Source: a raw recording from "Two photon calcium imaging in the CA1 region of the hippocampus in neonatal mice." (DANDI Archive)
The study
The authors image hippocampal area CA1 by two-photon microscopy in unanaesthetised, head-fixed mouse pups 5 to 12 days old, usually recording spontaneous movements at the same time, to relate the activity of pyramidal cells and inhibitory interneurons to movement and age.

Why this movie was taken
It is one session of that collection, not chosen for what it shows, and may be uneventful. GAD-Cre pup 191122_191204, postnatal day 12, spontaneous activity, no stimulus. One grey panel shows the lower part of the CA1 pyramidal cell layer. GCaMP6s, from virus injected at birth, is in both pyramidal cells and interneurons; brightening reports calcium rises. The tdTomato channel marking interneurons is not shown, so the two classes cannot be told apart by label. The clip is an excerpt of 168 frames, 0 to 59.36 s, about 0.36 s apart, each averaging 3 raw frames; 1 µm per pixel (nominal). Recorded movements: twitches at 7.8, 24.8, 39.4 and 46.6 s; complex movements at 26.9-28.4 s; walking or running at 54.4-59.4 s. The authors motion-corrected the data, but body movements can still shift the focal plane. Edges trimmed, lightly smoothed, fixed contrast, gamma 0.8; no bleaching correction; orientation may be rotated or mirrored.

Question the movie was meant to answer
Which cells change in brightness, when, and does this bear any relation in time to the pup's movements?

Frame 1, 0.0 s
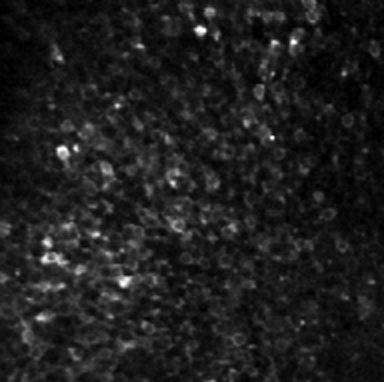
This is a sheet of CA1 in an awake 12-day-old pup, cut through the lower pyramidal layer, where densely packed pyramidal somata are mixed with fewer GABAergic interneurons. When a neuron fires, calcium enters through voltage-gated channels and binds GCaMP6s, which brightens within a few hundred milliseconds and fades over a second or more, so each transient outlasts the spikes behind it. In newborn rodents, sensory feedback from twitches is thought to drive CA1 through the entorhinal cortex (PMC10217913). Published work places a change near the end of the first postnatal week or soon after, as inhibition around pyramidal somata strengthens and movement comes to be followed by reduced firing. This recording tests how a P12 network behaves around twitches and locomotion.

The pup has no recorded movement until 7.8 s. Many somata are rings, because GCaMP6s fills the cytoplasm and is largely excluded from the nucleus, and a haze of neuropil glows between them. One frame cannot say whether this is the resting level or the calcium left by recent firing. A few scattered cells and one loose cluster are much brighter. They may be firing, but high expression, calcium-overloaded cells with filled nuclei, or interneurons with higher resting signal would look the same; only their change over time can decide.

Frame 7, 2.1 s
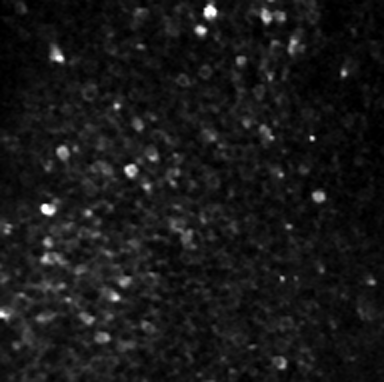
A broad bout of activity is ending just as a few scattered cells switch on, with no movement recorded. The old cluster, most rings and the surrounding neuropil fade together, and the whole sheet loses about a quarter of its brightness by 2.1 s, as expected when firing has stopped and calcium is being cleared. The first frame therefore caught the tail of earlier activity.

Against this fall, one soma near the middle and an isolated cell far across the field begin to climb at 0.7-1.1 s and brighten side by side, and a tapering soma near the far edge rises with them. Shared input to these distant cells is a likely reason, since nothing between them follows. Two others have their own timing: a soma beside the cluster goes from barely visible at 1.4 s to the brightest in its area at 2.1 s, and another far from it flares in the same frame. These are probably separate bursts of spikes.

Slow focal drift could contribute, because some dim rings disappear and others come into view; it explains sharp local rises beside a steadily fading cluster less well.

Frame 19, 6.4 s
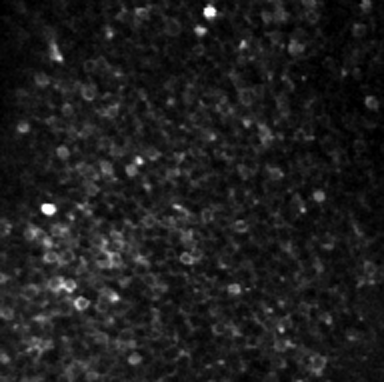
The network moves from a few separately active cells to broad recruitment, more than two seconds before any recorded movement. The soma nearer the middle and the isolated one across the field dim from about 3 s, as expected when firing stops and calcium is cleared. New cells join one by one: one below the old cluster at 3.6 s, a ring-shaped neighbour by 5.0 s. Then many rings join from 5.3 s on, about twenty in each third of a second, and the whole sheet gains about a third in brightness by 6.4 s. Their dark nuclei suggest healthy cells, and their number makes many of them probably pyramidal.

The rise comes within about a second in every part of the sheet, with no direction of spread, which suggests a common drive, probably from CA3 or the entorhinal cortex, more than activity passed between neighbours. In other work on unanaesthetised or lightly sedated pups of this age, CA1 generates such network bursts from its own dynamics once inputs push it (PMC9762703).

The soma that flared at 2.1 s stays at the display limit, so it either keeps firing or clears calcium slowly. Some rings may be drifting into focus, though persistent bright somata hold position.

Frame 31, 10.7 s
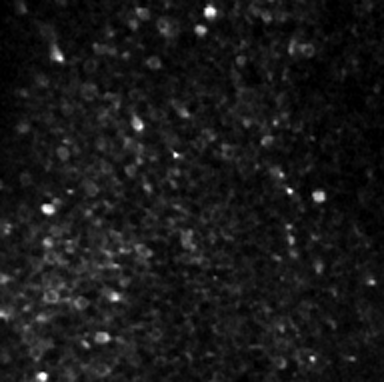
The broad recruitment crests exactly at the twitch and then collapses, while activity shifts to a scattered set of cells. Rings and neuropil keep brightening until 7.8 s, when the sheet is about 65% above its level at 5 s. They then fall steadily, with half of the gain gone by about 9.3 s and nearly all of it by 10.7 s. This fits firing that stopped and GCaMP6s releasing its calcium. Inhibition recruited by the movement could have ended it, as expected at P12, but the burst began 2.4 s before the twitch and may simply have run its course.

Against this fading background, about fifty somata and small processes brighten within two seconds of the twitch. One soma beside the cluster rises by 8.5 s, another below it peaks near 9-10 s, and one farther up climbs from 9 s. The isolated soma across the field jumps at 8.9-9.2 s, together with a nearby string of bright beads, probably a varicose dendrite or axon. Their gradual rise over several frames and decay over seconds fit calcium better than a jump of focus. They could be interneurons activated with the movement, but no visible link joins the string to that soma.

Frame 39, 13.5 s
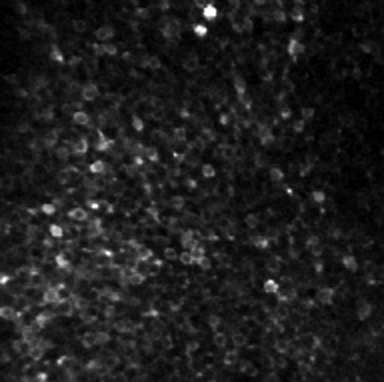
A second broad recruitment builds, this time about four seconds after the twitch and with no movement recorded. It again grows cell by cell: a soma below the persistently bright one near the old cluster, a faint ring at 11.0 s, is bright by 12.1 s. Another ring joins at 12.4 s, and many more at 13.2-13.5 s, including a tight group of adjoining rings, a soma with short tapering processes and an isolated cell across the field. By 13.5 s the sheet is about a third brighter than at 11.4 s and still rising. Two such build-ups about six to seven seconds apart suggest a recurring internal drive. Its source is probably upstream, since CA1 pyramidal cells are held to excite mainly interneurons and each other only weakly (PMC13753995). The twitch therefore did not silence the network for long.

The earlier isolated soma dims, and most of the beaded string fades by 13.5 s. Their similar decline is compatible with one neuron but does not prove it. Some focal drift may swap cells in and out of view, although the brightest somata stay in place and the staggered onsets favour firing.

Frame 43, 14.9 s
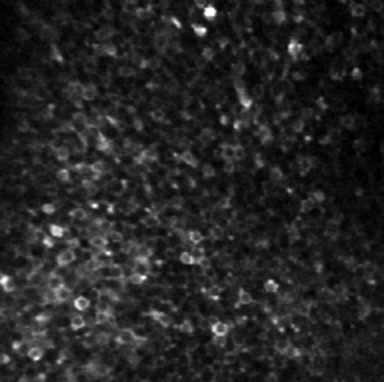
The second recruitment surges across the whole sheet with no movement recorded. Every region brightens in step, and by 14.9 s the field is about 70% above its level at 11.4 s and already brighter than it was at the first twitch. A ring-shaped soma below the old cluster appears at 13.9 s and brightens steadily to 14.9 s; the same cell also fired in the first episode. Another, well below the tight group of adjoining rings, climbs similarly from 13.5-13.9 s. Both keep dark nuclei and nearly the same outline, so rising cytoplasmic calcium, probably from a burst of spikes, explains them best. Membership still turns over inside the shared rise: the soma with tapering processes and several rings above the old cluster fade as others join. The network is therefore driven as a whole while individual cells take short turns, which fits common input better than a relay from cell to cell.

Focal drift may contribute: a compact soma below the persistently bright one opens into a wider ring, another ring shrinks to a bright edge, and elongated processes appear elsewhere. It cannot easily explain a rise of similar size everywhere, with the brightest somata holding position.

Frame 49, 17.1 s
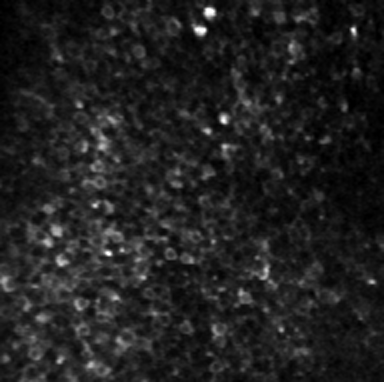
The second recruitment crests at 15.3 s, about 80% above its starting level and the strongest so far, and then winds down, all without any recorded movement. So neither the start nor the end of such an episode needs a twitch. That weakens my suggestion at 10.7 s that twitch-recruited inhibition stopped the first one. The two rings that were climbing at 14.9 s, one below the old cluster and one below the tight group, peak at 15.3 s and dim steadily through 17.1 s, as expected when firing stops and calcium is cleared. The whole sheet follows the same slow fall.

The field does not fall silent: a compact cell above the middle brightens by 16.0 s, one just above it strengthens at 17.1 s, and an isolated cell at the far edge appears at 16.7 s. These are probably separate bursts, with local inhibition or fatigue perhaps limiting each cell's turn.

The optical plane may have shifted as well. Dim, unlit-looking rings emerge where none were visible, a thin curved process comes into view from 16.4 s, and an elongated bright cell gives way to a ring. Some individual losses and gains may therefore not be firing changes.

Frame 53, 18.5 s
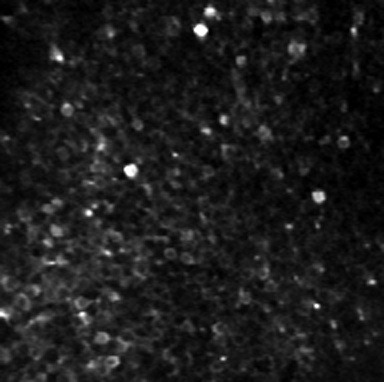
As the second recruitment dies away, the scattered set that lit up after the first one switches on again, with no movement recorded. The rings and haze around the old cluster keep fading, while the soma nearer the middle goes from invisible at 17.4 s to a clear dark-centred ring at 17.8 s and reaches the display limit by 18.5 s. The isolated soma far across the field climbs almost in step, as it did with the same partner at 1-3 s, and the tapering soma near the far edge and fainter cells rise with them. Somata that brightened after the first twitch are about five times as likely as the rest to brighten here (35% against 7%). Their shared return over such distances suggests common input to a fixed group of cells more than local spread. They could be interneurons that fire as pyramidal activity falls, but sparse pyramidal bursts would look alike. Because no twitch is recorded here, the group seems tied to the end of an episode, unless a small movement went unnoticed.

Focal shift may contribute, since small processes and rings come and go around 17.8 s. The change from ring to filled soma in place over three frames, however, fits accumulating calcium better than a single change of plane.

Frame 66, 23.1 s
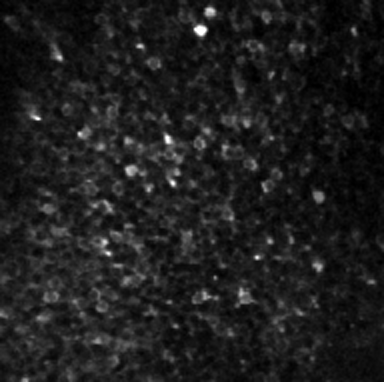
CA1 first goes quiet, then starts a third broad recruitment well before the next twitch. The two distant somata that rose together at 18.5 s also dim in parallel, slowly from about 20 s, which supports shared input, although similar calcium clearance would look alike. Meanwhile only scattered cells take turns: one below the nearer of these somata at 19.2 s, its neighbour at 19.9 s, and a soma with short processes across the field by 21.7 s.

The sheet starts to brighten at about 21.3 s, and many rings and the neuropil join at 22.0-22.8 s. This time the rise leads away from the old cluster: the regions above and across the field gain more by 23.1 s, and the cluster itself lags. Many rings have dark nuclei, so they are probably pyramidal cells receiving common drive, whose balance differs from one episode to the next. Since the twitch comes only at 24.8 s, its feedback cannot cause this rise. Two of three episodes now start two to three and a half seconds before a twitch, too few to show a link.

Some faint rings may have drifted into focus, but persistent somata hold position while recruitment grows.

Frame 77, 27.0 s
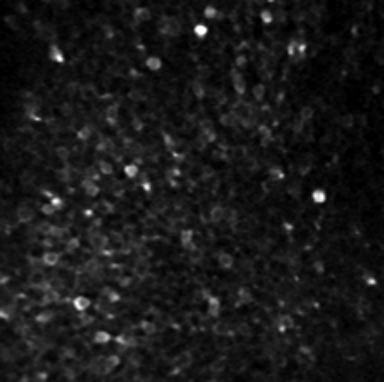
The third recruitment crests at the twitch at 24.8 s, then gives way to the scattered set once more. Many rings and the neuropil surge at 24.2-24.5 s, so the build-up again precedes movement feedback. One ring-shaped soma below the old cluster goes from barely visible at 23.8 s to the brightest nearby by 24.9 s and decays slowly, probably after a burst of spikes. It is the same cell that fired in both earlier episodes.

From 25.2 s the rings and neuropil fade. The isolated soma across the field and the one nearer the middle, the pair from 18.5 s, reach their dimmest at 24.9 s and then climb together to 26.3 s. They are not alone: of 18 somata that rose both after the first twitch and at 17.4 s, 13 rise again, against about one in nine of the rest. A recurring group that comes on as pyramidal firing falls would fit interneurons, but their identity is unknown. The complex movement starting at 26.9 s comes too late to cause it.

Tissue may move a little around the twitch, but the pattern of cells does not jump there: a pale, block-shaped structure only loses contrast as its surroundings brighten from 24.2 s, and regains it by 25.9 s.

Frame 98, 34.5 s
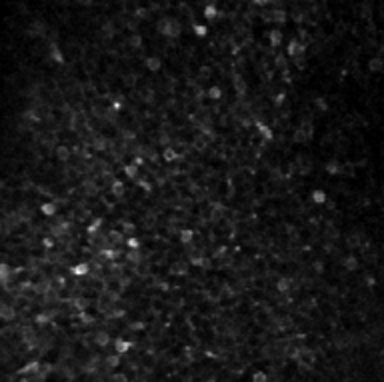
CA1 stays in a sparse state through and after the complex movement (26.9-28.4 s), with individual cells taking turns. The soma nearer the middle strengthens to 28.8 s, then fades from 29.1 s. The isolated one across the field stays near its maximum until 30.6 s and dims later, so shared input does not fully set this pair's timing. A bright soma at the far edge flares at 27.7-28.1 s, during the movement. Below the cluster, the ring from the third recruitment keeps losing calcium while its immediate neighbour peaks at 29.5 s. Another soma appears abruptly at 29.1 s, and the one that flared at 2.1 s fires again, peaking at 31.3 s.

This low activity could reflect movement-recruited inhibition, as expected at P12, but the fading began at about 25 s, and a similar lull at 19-21 s had no recorded movement.

From 31 s the sheet brightens slightly, by about a fifth up to 34.1 s, and a few scattered somata light up by 34.5 s. This is far weaker than the earlier episodes, and the next twitch is almost five seconds away. An elongated process emerging during the movement, and rings swapping later, probably partly reflect focal shift.

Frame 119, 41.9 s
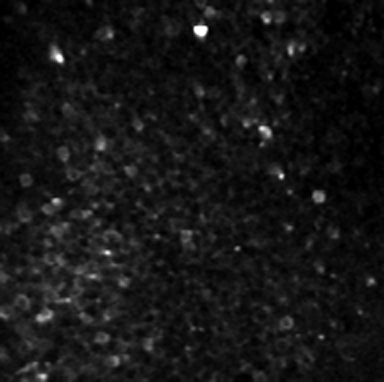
CA1 goes through only a slow, weak recruitment around the twitch at 39.4 s, and the clearest response follows the twitch. The scattered somata seen at 34.5 s mostly dim by 37.0 s; instead, a knot of adjoining rings near the old cluster brightens then, and more rings and neuropil join by 38.4-39.5 s. The sheet gains only about 20% between 36.3 and 40.2 s, against 65-80% in the first three episodes, and a rise of similar size at 31-34 s led to no twitch. So this one barely supports a link between recruitment and movement.

After the twitch the scattered set returns sharply. Two somata far from the cluster start up by 40.2 s and stay bright at 41.9 s. The isolated soma across the field, which had dimmed slowly to near background by 39.8 s, climbs again in place from 40.2 s. Sixteen of the 18 somata that rose both after the first twitch and at 17.4 s rise here, while many rings fade. Movement-activated interneurons curbing pyramidal firing would fit, though no cell's identity is known. A return to the earlier focal plane could mimic part of this, but the isolated soma fades over seconds, as calcium does, and its neighbour stays visible when it returns.

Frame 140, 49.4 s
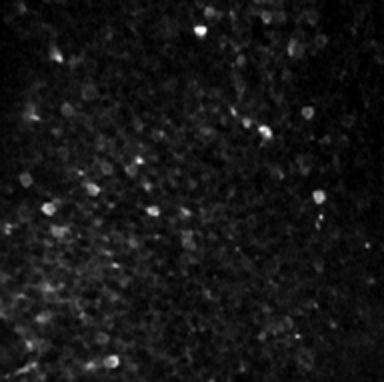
CA1 goes through a fifth, moderate recruitment before the twitch at 46.6 s, then returns to sparse firing. After the fourth episode fades, the sheet is at its dimmest at 43.4 s. A few rings join at 44.4 s, and many rings and their neuropil brighten at 45.1-45.9 s, a gain of about a third that crests 0.8 s before the twitch, so twitch feedback again cannot start the rise. Four of five episodes now crest within a second of a twitch, perhaps because one brain state produces both.

The familiar isolated soma fades smoothly to its dimmest at 46.6 s and then recovers in place from 46.9 s, just as it turned upward after the three earlier twitches. Slow decay followed by renewed firing explains this better than a shift of plane. Of the 18 somata that rose after the first twitch and at 17.4 s, 11 rise again here.

Rings fade while these scattered somata brighten: one near the middle at 47.3 s, another beyond the old cluster from 48.7 s, and the far ones beside bright beads, possibly their processes, by 48.3-48.7 s. Interneurons restraining pyramidal cells would fit, but cell identity remains unresolved.

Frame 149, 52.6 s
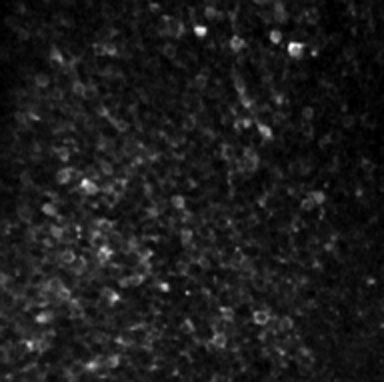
CA1 enters a sixth broad recruitment with no recorded movement, starting about four seconds before the run at 54.4 s. The scattered somata active after the twitch fade, as firing stops and calcium clears, while new cells join in two steps. In the first, a ring on the far side of the old cluster is clear by 50.5 s and a distant isolated soma appears at 51.2 s. After a pause, compact somata strengthen at 51.9 s and many rings with dark nuclei, and the haze between them, brighten by 52.6 s. The distant soma's neighbour climbs from a dim ring at 51.9 s to the display limit at 52.6 s, which fits a strong spike burst.

Locomotion feedback cannot start this rise. The last three build-ups began about six to seven seconds apart, so the drive is probably internal and recurring, though a shared arousal change could also precede movement.

The familiar isolated soma dims again as a ring emerges beside it. The fading soma keeps its place, so the ring is probably a recruited neighbour, although a small change of plane cannot be excluded.

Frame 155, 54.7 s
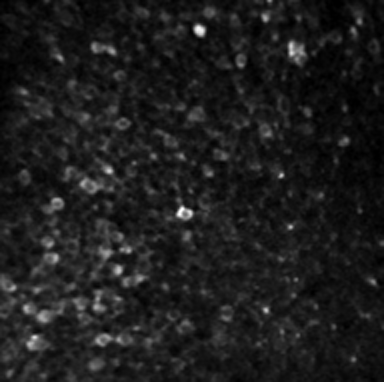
CA1's sixth recruitment crests at 53.7 s, about 75% above its starting level, and begins to break up as the run starts at 54.4 s. Cells join in sequence around the old cluster: a ring and the elongated bright pair beside it rise at 53.0-53.3 s, more rings follow just below by 54.0 s, and another opens up at 54.4 s. Rings far across the field and the neuropil haze brighten at almost the same time, so a shared drive to the whole sheet remains the best explanation. Five of six episodes now crest within a second of a movement, which suggests that a changing brain state brings about both; the second and largest episode, with no movement recorded, is the exception.

By 54.7 s the pair, the haze and the distant rings dim, while one soma near the middle, which also lit up after the last twitch, goes from a faint ring to the display limit with its nucleus still dark, probably a strong burst. Running-recruited inhibition could contribute to the dimming, but many rings and processes swap abruptly in this frame, so a running-related plane shift probably explains part of it.

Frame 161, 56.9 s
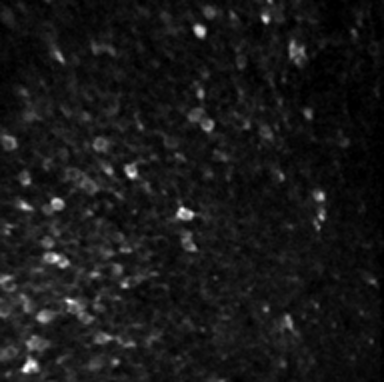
Running begins to look like a state of its own in CA1: the broad recruitment drains away while a small set of cells switches on. Rings and neuropil haze around the old cluster dim gradually through 56.9 s, a slow fall that fits calcium clearance after firing stops and continues well past the jump of plane at 54.7 s.

Against that decline, cells join at staggered times. The soma nearer the middle, which came on as earlier episodes ended, climbs from a faint ring at 55.1 s. A partner lights up beside an already bright soma at 55.8 s, and a soma below the cluster flares at 56.2-56.5 s. The soma that burst at 54.7 s stays bright, so it is probably still firing.

The far isolated soma also climbs again from 55.1 s, as it did after all four twitches, and the beads below it brighten with it, as they did after the last one. Of the 18 somata that rose after the first twitch and at 17.4 s, 11 rise at the start of this run. They may be a group of movement-activated interneurons, and inhibition from such cells would explain the dimming, but their identity is unproven, and newly revealed rings and processes show that focus still shifts.

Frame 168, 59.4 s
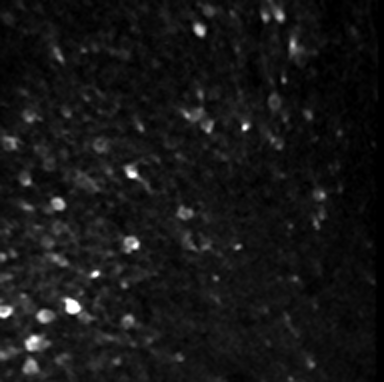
CA1 stays in its sparse running state: the broad recruitment stays low while a few cells take over, and no clear seventh build-up starts before the recording ends. One soma in the old cluster climbs from a partial ring at 56.9 s to the display limit by 58.3 s and holds there, its nucleus no longer dark, probably sustained firing. A ring nearby appears at 59.0 s and strengthens at 59.4 s, as does a soma below. The middle soma that burst at 54.7 s and the elongated pair dim, so firing probably moved on.

Running also rocks the tissue through the focal plane. The soma nearer the middle shows a process at 57.6-58.3 s, becomes round at 59.0 s, then shows it again, and the whole sheet dims and brightens with these shifts. The far soma and its beads flicker in step with them, so during the run itself their brightness cannot be read as firing.

Overall, broad recruitment crested close to four twitches and the run, and the same scattered cells came on each time it ended. This fits movement-linked inhibition at P12, but the strongest episode and a similar handover at 17-18 s had no recorded movement, which leaves that unproven.

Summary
CA1 in this P12 pup alternates between broad recruitment, when many dark-nucleus rings (probably pyramidal cells) and the neuropil brighten everywhere within about a second or two, and sparse states with a few bright somata. GCaMP6s outlasts the spikes it reports, so fades lag the end of firing. The clip opens on the tail of one episode. Six more crest at 7.8, 15.3, 24.5, 40.2, 45.9 and 53.7 s, 6 to 16 s apart. Four are strong (65-80% rises of the whole sheet); those at 40.2 and 45.9 s are weak (20 and 35%), and another small rise at 31-34 s is no smaller. Cells join at staggered times but no direction of spread is seen, which suggests a common drive from outside the local cells. As each episode ends, much the same scattered somata come on (0.7-3, 8-10, 17.4-19, 25-27, 40-42, 47-49 and 55-57 s). Inhibition by interneurons would explain this handover, but no cell's class is known. Changes of focal plane are clear only during running; elsewhere they may swap individual rings but do not explain the episodes.

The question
Yes in part. Rings and neuropil start to brighten two to four seconds before all four twitches and the run, and crest within 0.8 s of each, so feedback from the recorded movements cannot start these rises. After each movement they fade, and a scattered group brightens within two seconds: of 18 somata that rose both after the first twitch and at 17.4 s, 11 to 16 rose again at each later twitch and at the run, against about one in ten of the rest. The relation is not exclusive: the strongest episode (15.3 s), and the handover that followed it, had no recorded movement, and the complex movement fell within a lull. The brightness at movement times is higher than expected by chance, but only modestly with five events (about 1 in 25), and interneuron involvement is unanswered without tdTomato.

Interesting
1. Movements fall at the crest of recruitment. In another recording from this pup, in the upper part of the layer, the sheet brightens about every six seconds, often with no recorded movement, and its twitch, two startles and complex movement all begin within 0.6 s of a crest. Internally generated CA1 bursts are known at this age (PMC9762703). A shared arousal or sleep-wake change could drive both, or small unrecorded movements could come first. Confidence is moderate. Align calcium from many sessions to muscle recordings, compare with shuffled movement times, and record brainstem or entorhinal activity.

2. A fixed group of cells takes over as recruitment ends. They could be interneurons that curb pyramidal firing, but overloaded pyramidal cells or a returning focal plane could look similar. Their slow decay in place, and one soma's change from ring to filled cell, favour calcium. Confidence is moderate that the group is real and low that it is inhibitory. Use tdTomato to identify them and correct for depth, then silence interneurons and see whether recruitment lasts longer.

3. Two members of that group, far apart, rose together at 1-3, 17.8 and 25-26 s, but only one of them rose after the first twitch, and they parted after 29 s. They may share input intermittently. Confidence is moderate. Compute pairwise correlations after motion correction using a static reference signal or volumetric imaging.

